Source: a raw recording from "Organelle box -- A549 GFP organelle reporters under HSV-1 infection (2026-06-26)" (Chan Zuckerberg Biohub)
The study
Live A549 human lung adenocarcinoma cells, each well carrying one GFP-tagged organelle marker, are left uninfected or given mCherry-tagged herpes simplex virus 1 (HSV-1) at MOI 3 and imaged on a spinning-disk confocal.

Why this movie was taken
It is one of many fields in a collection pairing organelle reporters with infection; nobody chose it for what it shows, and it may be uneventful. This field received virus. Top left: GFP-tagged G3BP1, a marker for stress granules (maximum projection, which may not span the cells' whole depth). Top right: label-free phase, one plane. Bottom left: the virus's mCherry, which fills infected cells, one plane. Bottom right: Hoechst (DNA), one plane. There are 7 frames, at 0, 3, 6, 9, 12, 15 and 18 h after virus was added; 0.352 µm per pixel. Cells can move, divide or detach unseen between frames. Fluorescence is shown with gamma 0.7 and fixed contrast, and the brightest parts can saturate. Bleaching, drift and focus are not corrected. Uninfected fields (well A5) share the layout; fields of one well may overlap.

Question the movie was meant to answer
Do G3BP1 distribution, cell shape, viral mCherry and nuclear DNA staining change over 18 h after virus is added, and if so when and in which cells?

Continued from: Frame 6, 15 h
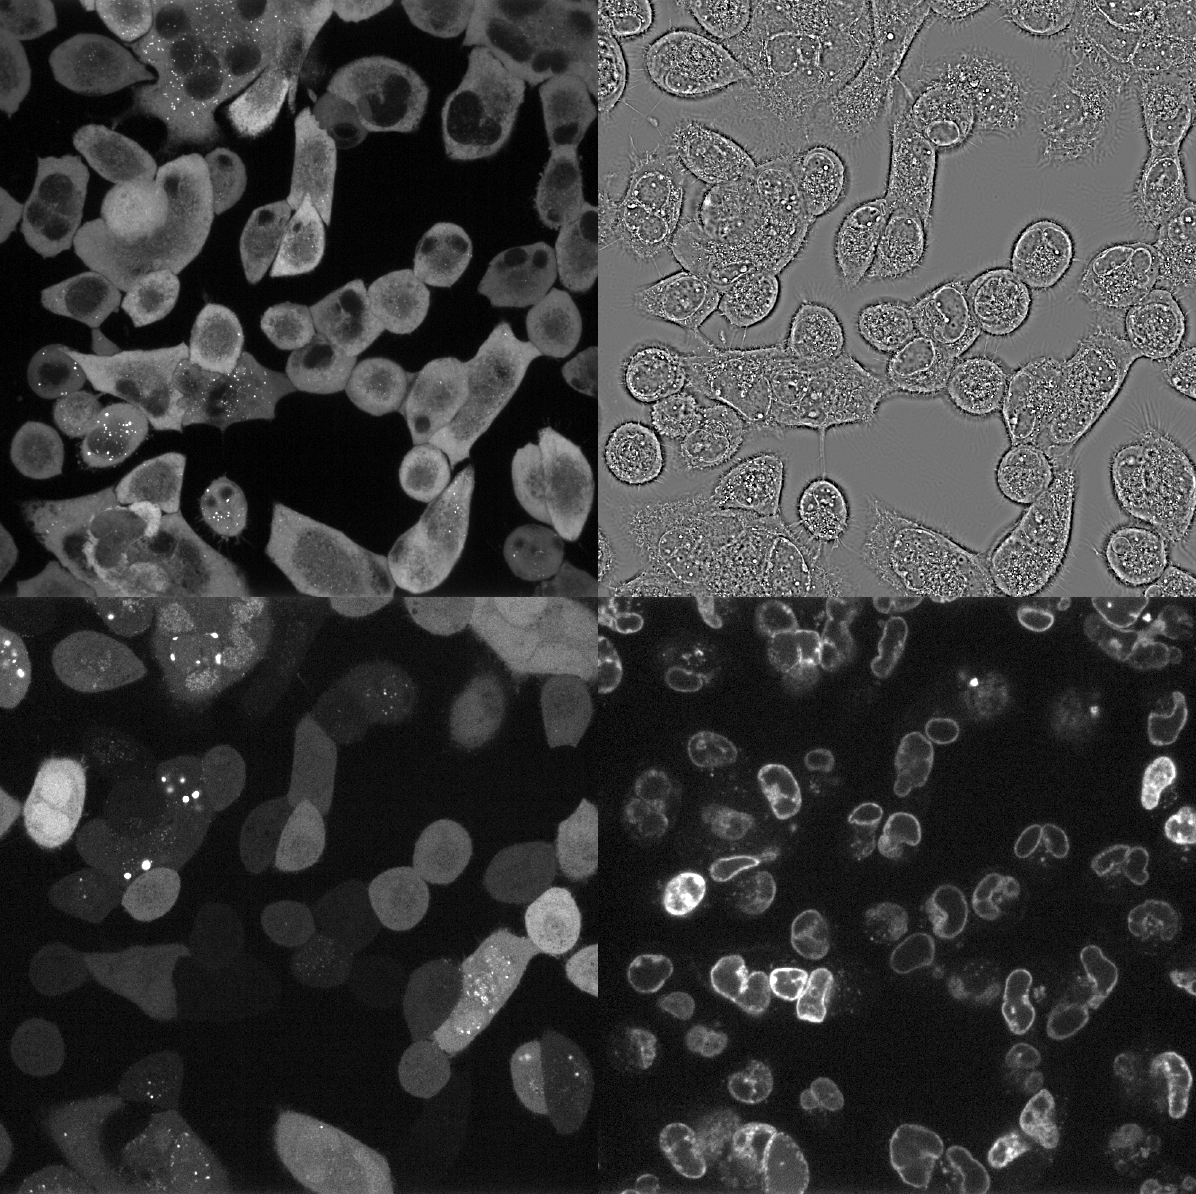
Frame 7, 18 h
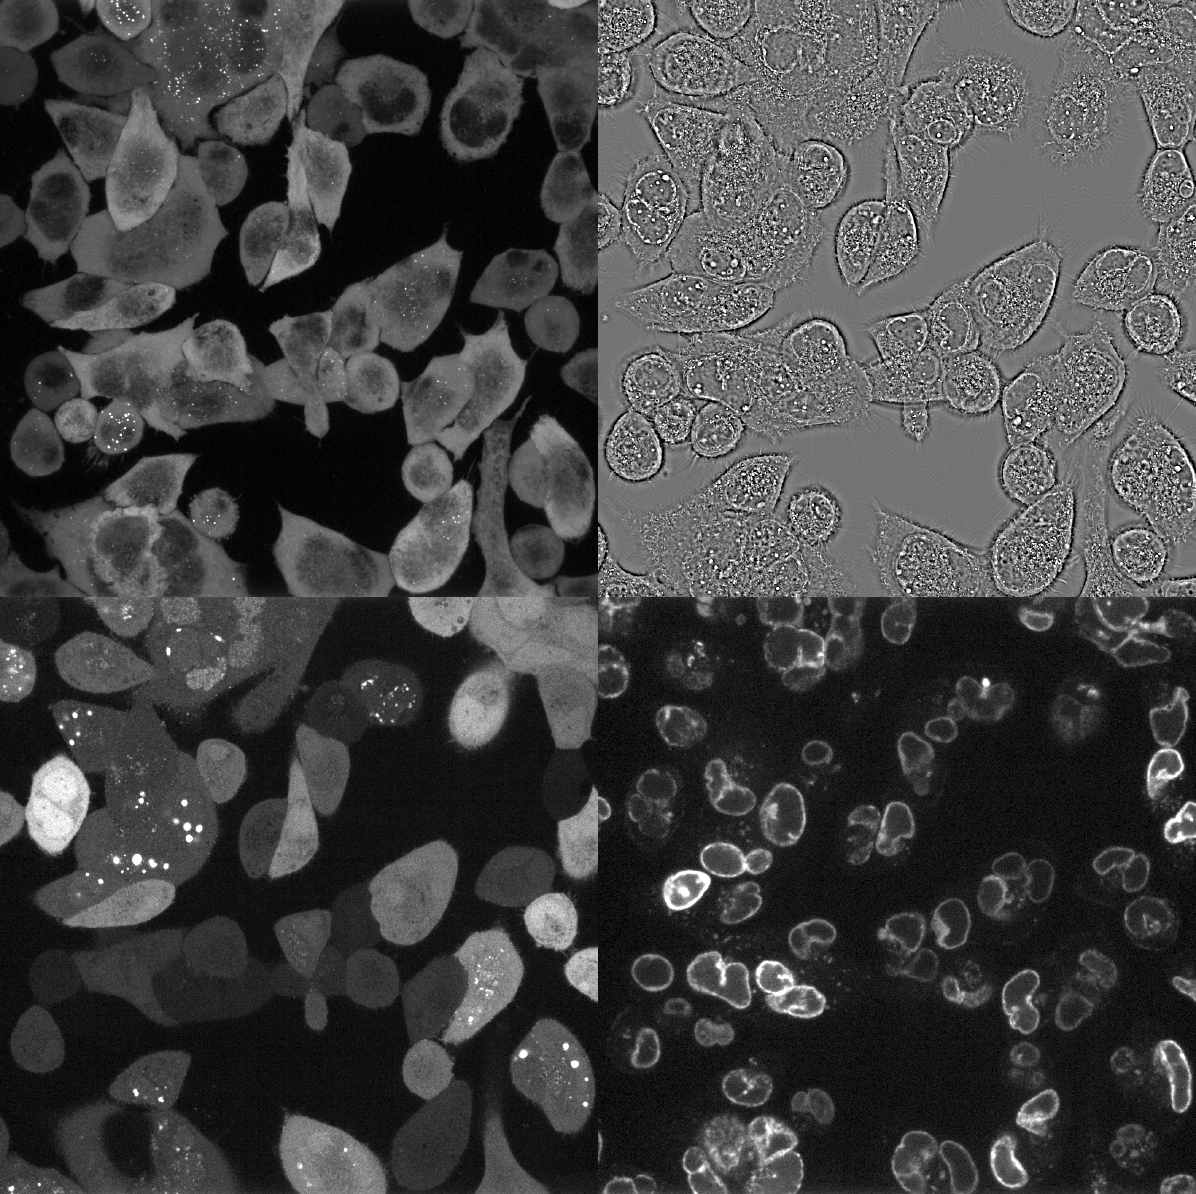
By 18 h infection has deepened rather than killed the sheet: mCherry fills about nine-tenths of the cell area, and viral protein is gathering into larger bodies. In the flat cluster at the left, a few bright bodies have become many, lying inside hollow Hoechst rims, and a cell right of the top multinucleate area has stronger specks in its lobed nucleus. These may be nuclear assembly sites or aggregates of tagged protein.

Several cells have respread, including the round cell on the left cluster, so retraction was partly reversible here. Two rounded mCherry-positive cells mid-sheet now appear as one large cell with a single phase outline around about three nuclear bodies, the number the two held before, so they have probably fused, possibly driven by viral glycoproteins.

G3BP1 puncta are more prominent in the mCherry-positive multinucleate cell and have increased in the probable fused cell, while the former diamond-shaped cell, now clearly mCherry-positive, keeps finer, dimmer ones. Infection therefore doesn't strictly prevent condensation, but the brightest mCherry cells remain mostly diffuse. Two compact cells that still hold granules, one since 6 h, are among the few without mCherry, so granules may accompany delayed or blocked viral expression.

Uninfected cells meanwhile kept spreading and dividing, with solid nuclei and diffuse G3BP1, so these changes go with infection. G3BP1 signal per cell area has also fallen by about a third, against 7–14% without virus, perhaps from host shutoff.

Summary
G3BP1 normally stays dispersed in the cytoplasm and condenses with stalled mRNA into stress granules; HSV-1 takes over nuclei while restraining the PKR signalling that triggers them. At 0 h the A549 sheet was nearly continuous, with diffuse G3BP1 and no viral mCherry. Cells began retracting by 3 h, and the sheet had opened by 6 h, when mCherry was just detectable in one or two cells, the first already with a hollow nuclear body. By 9 h about thirteen cells were mCherry-positive and Hoechst was becoming hollow rims, as expected if viral replication compartments push chromatin outward. G3BP1 granules were clearest in a minority without obvious mCherry. From 12 to 18 h, mCherry spread to nearly every cell, hollow rims became the rule, and some cells collected bright viral bodies in their nuclei. Granules followed different courses: one compact cell kept them from 6 to 18 h without mCherry, another lost them, and a multinucleate cell had them at 6 h, lost them as mCherry came on and regained them by 15 h. Some cells partly respread, and widespread death was not visible by 18 h.

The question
Yes, all four readouts change. Cell shape changes first (3–6 h), in far more cells than show mCherry; cell cover falls from about 91% to 63% of the field by 15 h, then rises to 69%. mCherry-positive cells make up about 1, 16, 42, 74 and 91% of the cell area at 6, 9, 12, 15 and 18 h. Nuclei dimmer inside than at the rim rise from 2% at 0 h to 43% at 9 h and 84% at 18 h. G3BP1 condenses in a minority, mainly mCherry-negative cells at 6–12 h and mCherry-positive multinucleate cells at 15–18 h, while the brightest mCherry cells stay mostly diffuse; its exclusion from nuclei also weakens, partly because cells thicken. Two uninfected fields show none of this: cells spread from about 40% to 87% cover, keep dividing, and keep solid, G3BP1-free nuclei. Two other infected fields, one from another well, repeat the main changes. Infection is therefore the likely cause, but the controls come from one well with sparser cells, and 3 h gaps leave some identities uncertain.

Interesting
First, viral mCherry takes two forms at 18 h: some very bright cells stay diffuse, while dimmer cells in the left cluster hold many bodies inside hollow nuclei. These may be assembly sites, or aggregates; fluorescent tags on a capsid protein can aggregate in nuclei without containing capsids (PMC3432071), and this virus's tag is not stated. I am confident of the pattern, not its identity; staining for capsid and ICP8 with z-stacks would test it.

Second, G3BP1 condensation may come in two phases, one before visible viral expression and one late, in multinucleate cells. In other cells HSV-1 replication induces granules at 24–36 h through STING and PERK (PMC13431489), so failing PKR control need not explain the late phase. Two cells at 15 h probably fused into one by 18 h, where puncta increased, and the top cell probably absorbed a neighbour by 9 h. Confidence is moderate for fusion and low for its link to granules; try minute-scale imaging with a membrane dye, PERK and PKR inhibitors, and eIF3 or poly(A) RNA staining to confirm stress granules.

Third, retraction precedes detectable mCherry and partly reverses in this field. Uninfected cells do not retract, so virus or its inoculum is responsible, but early viral signalling and a reaction to the inoculum are not separated; compare mock and UV-inactivated virus, with and without a ROCK inhibitor.

